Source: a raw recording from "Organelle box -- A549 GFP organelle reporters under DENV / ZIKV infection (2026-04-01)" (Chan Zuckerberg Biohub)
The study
Live human A549 lung adenocarcinoma cells, each well carrying one GFP-tagged organelle marker (SEC61B, TOMM20, EEA1 or CLTA), were imaged in 3D on a spinning-disk confocal, uninfected or after dengue or Zika virus was added.

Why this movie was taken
It is one of 18 dengue fields (wells D3, D4) with the CLTA marker, collected alongside 17 Zika and 17 uninfected fields so that organelles and cell shape can be compared over time. Nobody chose it for what it shows. Left panel: GFP-CLTA, a marker for clathrin-coated vesicles, as a maximum projection that may not span the cells' whole depth; gamma 0.7, fixed contrast, brightest parts can saturate. Right panel: label-free phase of the same field, one plane, reconstructed from brightfield. Scale 0.352 µm per pixel. Four frames, at 0, 6, 12 and 18 h after the first frame; filming began a few hours after virus was added, exact time and dose not given. No channel reports which cells are infected. Cells can move, divide or detach unseen between frames, and bleaching, drift and focus are not corrected. Fields of one well may overlap and are not independent replicates.

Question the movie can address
Do the distribution and brightness of the CLTA signal, and the number, shape and appearance of the cells, change or stay the same over 18 h in a dengue-exposed well?

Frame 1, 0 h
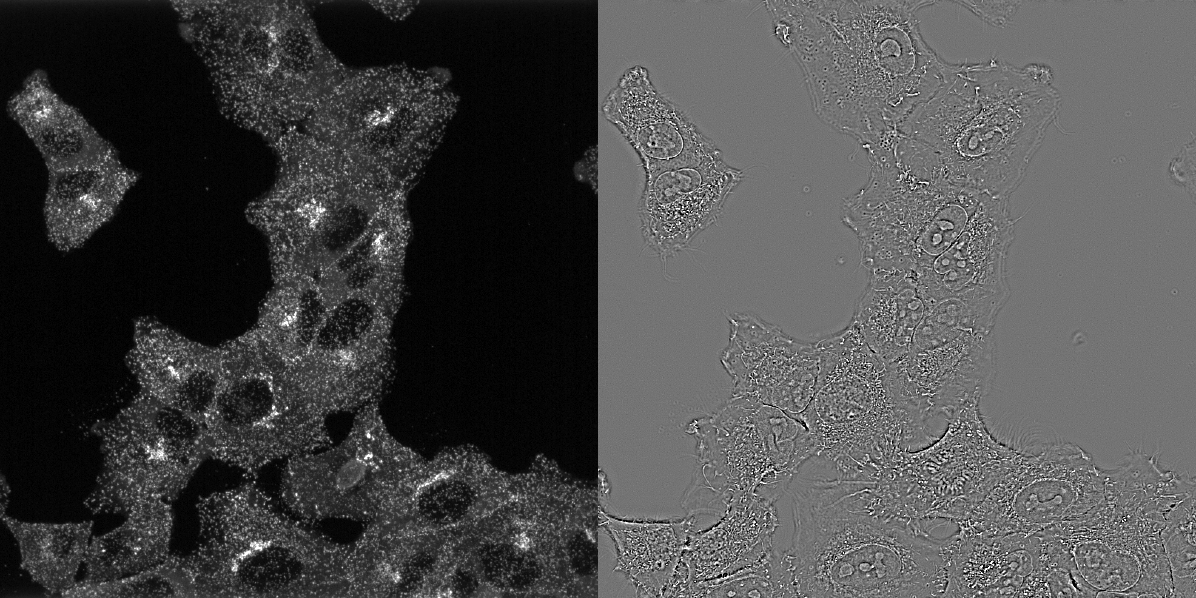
These A549 lung epithelial cells are running their clathrin traffic in what looks like an ordinary way at the start of filming. Clathrin light chain A helps form the coat that bends membrane into vesicles. At the plasma membrane, coated pits take in receptors and cargo; at the trans-Golgi network and endosomes, coats sort proteins onward. Both pools seem present: CLTA puncta stud nearly every cell out to its edges, probably mostly surface pits and peripheral endosomes, while a dense cluster beside many nuclei fits the trans-Golgi/recycling region. The haze between puncta is probably unassembled cytosolic clathrin, and nuclei are largely spared. A projection cannot separate surface from internal coats.

In other work, dengue virus commonly enters by clathrin-mediated endocytosis, then replicates on remodelled ER and leaves through the Golgi, so infection could touch this machinery early and late. The movie asks whether coat distribution or cell condition shifts over 18 h.

The cells are flat and adherent, forming a connected but incomplete sheet with an isolated pair alongside; phase shows intact nuclei with distinct nucleoli and no widespread rounding. One cell bordering the gaps in the lower sheet has a more diffuse signal and a bright oval body of unknown identity. Which cells are infected, if any, cannot be told.

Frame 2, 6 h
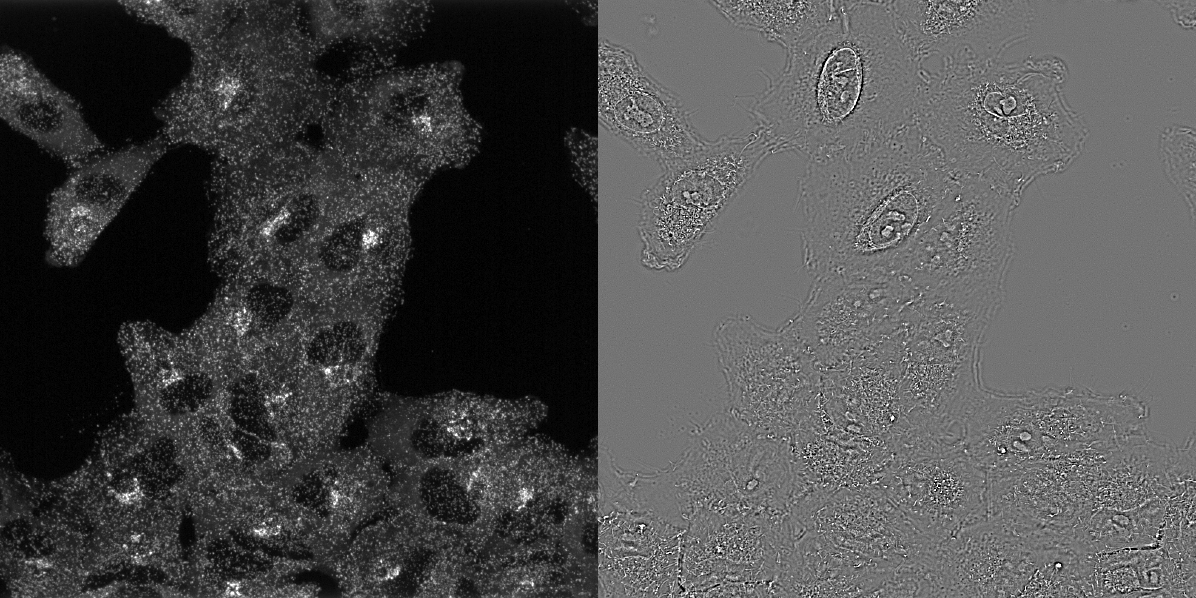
The cells spent these six hours spreading and migrating while keeping their clathrin organisation. Cell-covered area rose from about half to three-fifths of the field. The main sheet has closed most of its gaps, leaving small openings, and its free edge has advanced into the bare area beside the column as a broad lobe. The column has widened. The outlying pair, probably the same two cells, has elongated, and one now reaches the sheet by a tapered process. This is probably actin-driven protrusion followed by new cell contact, ordinary for subconfluent A549 cells; division or arrivals may also have helped fill the sheet.

CLTA still forms peripheral puncta and compact clusters beside most nuclei, so neither coat pool has collapsed. Puncta are about as densely packed over the cells as at 0 h, but they and the cells overall are roughly a tenth dimmer. Uninfected fields dim in the same interval, by a little less, so bleaching or thinner, spread cytoplasm is a likelier explanation than coat loss. The bright oval body is no longer evident, though a diffuse, puncta-poor patch remains near the residual gap.

No widespread rounding or detachment appears, so there is no overt cytopathic effect yet, which does not exclude infection.

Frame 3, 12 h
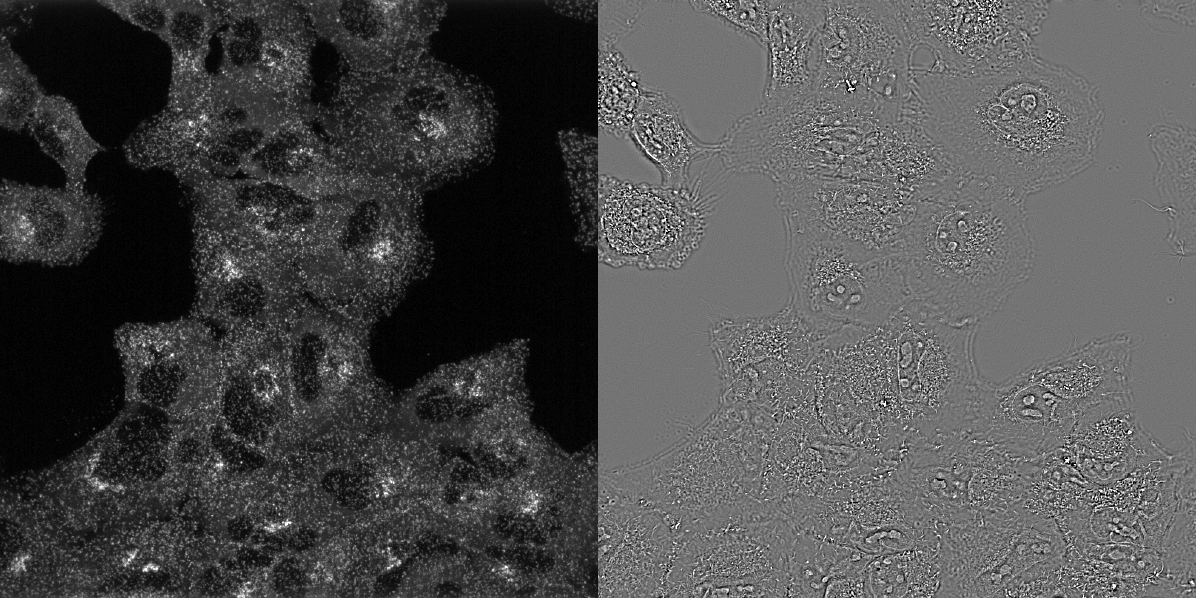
The cells keep migrating and probably dividing, while their clathrin traffic stays organised much as before. The column holds more, closely packed nuclei where two broad cells with sharply outlined nuclei lay at 6 h. Division would fit, but no mitosis was caught, and cells could also have moved in. The outlying pair has become a group of three, again by division or arrival.

The small outlying cell nearest the sheet is joined to it only by a thread-like link, close to where a thicker process reached at 6 h; whether this is the same cell or a newcomer cannot be told. The rounder cell beside it bears fine spikes on its free edge. The thread and spikes are probably retraction fibres or filopodia of cells pulling back or respreading. The rounder cell is still attached, so this does not look like cell death.

CLTA puncta still reach the cell margins, and mean brightness over the cells is unchanged since 6 h. Most cells retain a juxtanuclear cluster, but the brightest clusters stand out roughly an eighth less from their surroundings and a few look looser. Uninfected fields lose about as much in this interval, so a dengue effect on coats or viability is still not evident.

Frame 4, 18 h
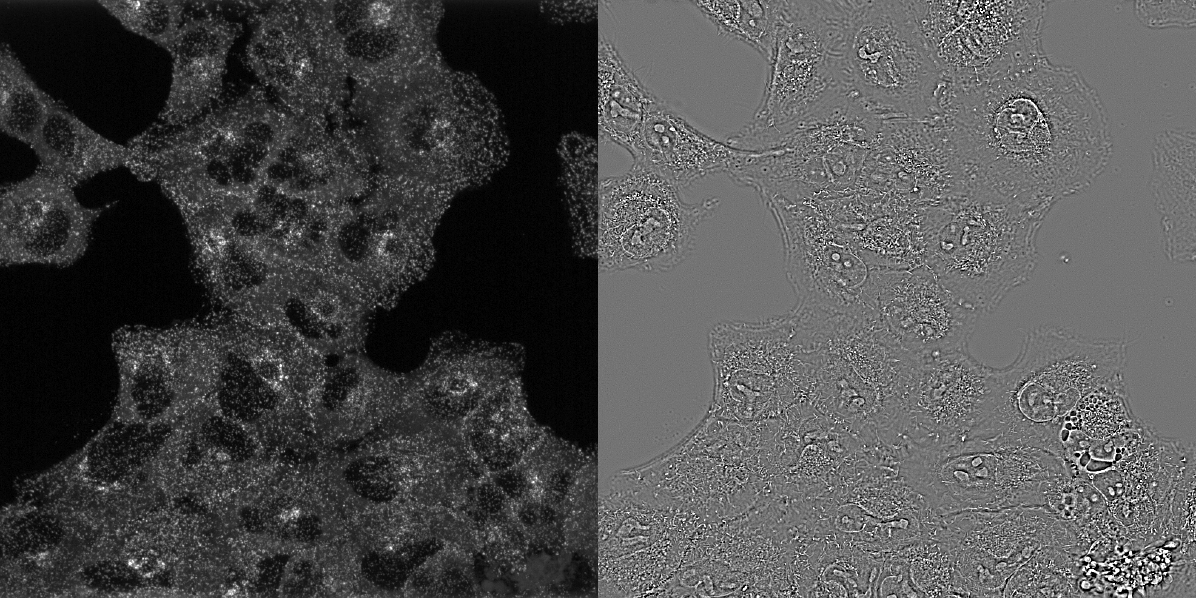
The juxtanuclear clathrin pool fades and loosens across the sheet, while surface and peripheral coats hold. The brightest clusters stand out about 20–30% less than at 12 h, clearest in the column's large right-hand cell, yet puncta still reach the margins and dim by only a few per cent. Bleaching would dim both pools, so it cannot explain this alone. Trans-Golgi/endosomal membranes may have dispersed or carry less clathrin; a change in the depth captured remains possible. Clusters in three uninfected fields fade by only about 2–11% in this interval. That fits a dengue effect without proving one, since infected cells are unmarked.

Two different cell disturbances also appear where cells were granular but intact at 12 h. Near the free edge, a cell carries round, bubble-like bodies about 2–4 µm across around its cytoplasm and nucleus, but still has CLTA puncta; this is probably vacuolation. In the field corner, a densely refractile, beaded mass has only diffuse CLTA without puncta, probably a blebbing, dying cell. Dengue cytopathology is possible, but so is ordinary culture death; an uninfected field also has a rounded, blebbed cell at this time.

Elsewhere, the outlying cell's thread has become a broad process overlapping the sheet. Its rounder neighbour has lost most of its spikes and extends a short protrusion, supporting active remodelling rather than death.

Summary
Clathrin coats form pits at the surface of these A549 cells and sort cargo at the trans-Golgi network and endosomes; CLTA marks both. At 0 h, puncta extend to the margins and a compact juxtanuclear cluster sits beside many nuclei, in a flat, incomplete sheet.

By 6 h, the cells have spread and migrated, closing most gaps in the sheet; the signal is about a tenth dimmer, but puncta are no sparser. By 12 h, the column holds more closely packed nuclei and the outlying pair has become three cells, through probable division or arrival; no mitosis was caught. The outlying group touches the sheet by a tapered process at 6 h, a thread at 12 h and a broad process at 18 h, so contacts are repeatedly remodelled.

At 18 h, juxtanuclear clusters are clearly looser and fainter while peripheral puncta persist. One cell near the free edge carries bubble-like bodies, probably vacuoles, and a beaded mass with diffuse CLTA in the field corner is probably a dying cell. Most other cells remain attached and spread.

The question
Partly answered. Peripheral CLTA puncta persist in all four frames, losing about a fifth of their contrast over 18 h, as they do in three uninfected fields (13–19%). Juxtanuclear clusters lose about 40–45% of theirs, most steeply from 12 to 18 h. Two other dengue fields, one from the same well, lose about 30–40%; the uninfected fields lose about 10–25%. Cluster fading therefore exceeds the shared dimming, though six fields are too few to settle it and depth or focus may contribute. Mean brightness per cell area falls about 11% by 6 h and only slightly afterwards. Cell-covered area rises from about half to 70% of the field through spreading and division or arrival. Appearance stays mostly healthy until the local disturbance at 18 h. The movie alone cannot attribute any change to dengue, because infected cells are unmarked.

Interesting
1. Juxtanuclear clusters fade more than peripheral puncta, clearest at 18 h in the column's large right-hand cell, and more than in the uninfected fields compared. This could mean trans-Golgi/endosomal dispersal or less clathrin recruitment there. Confidence is good for the change, low to moderate for a link to dengue. Test with TGN46, AP-1 and dengue antigen staining, scored blind across all dengue, Zika and uninfected fields.

2. The vacuolated cell keeps CLTA puncta, whereas the beaded mass in the corner has only diffuse CLTA. These could be early and late stages of one death process, or unrelated. Refractile or bubbly cells also appear by 18 h in both other dengue fields; three uninfected fields lack the vacuolated form, but one has a rounded, blebbed cell. Confidence is low for a viral cause. Test with faster 3D imaging, a death dye, ER and lysosomal markers, and viral antigen.

3. At 6 h, two column cells have sharply outlined nuclei but compact CLTA clusters; by 12 h closely packed nuclei occupy that region. The outlines need not herald division: in an uninfected field, a large cell keeps such a nucleus through several frames without dividing. They may instead reflect nuclear height or focus. Confidence is low. Test with a histone marker and cell-cycle reporter at intervals of minutes.

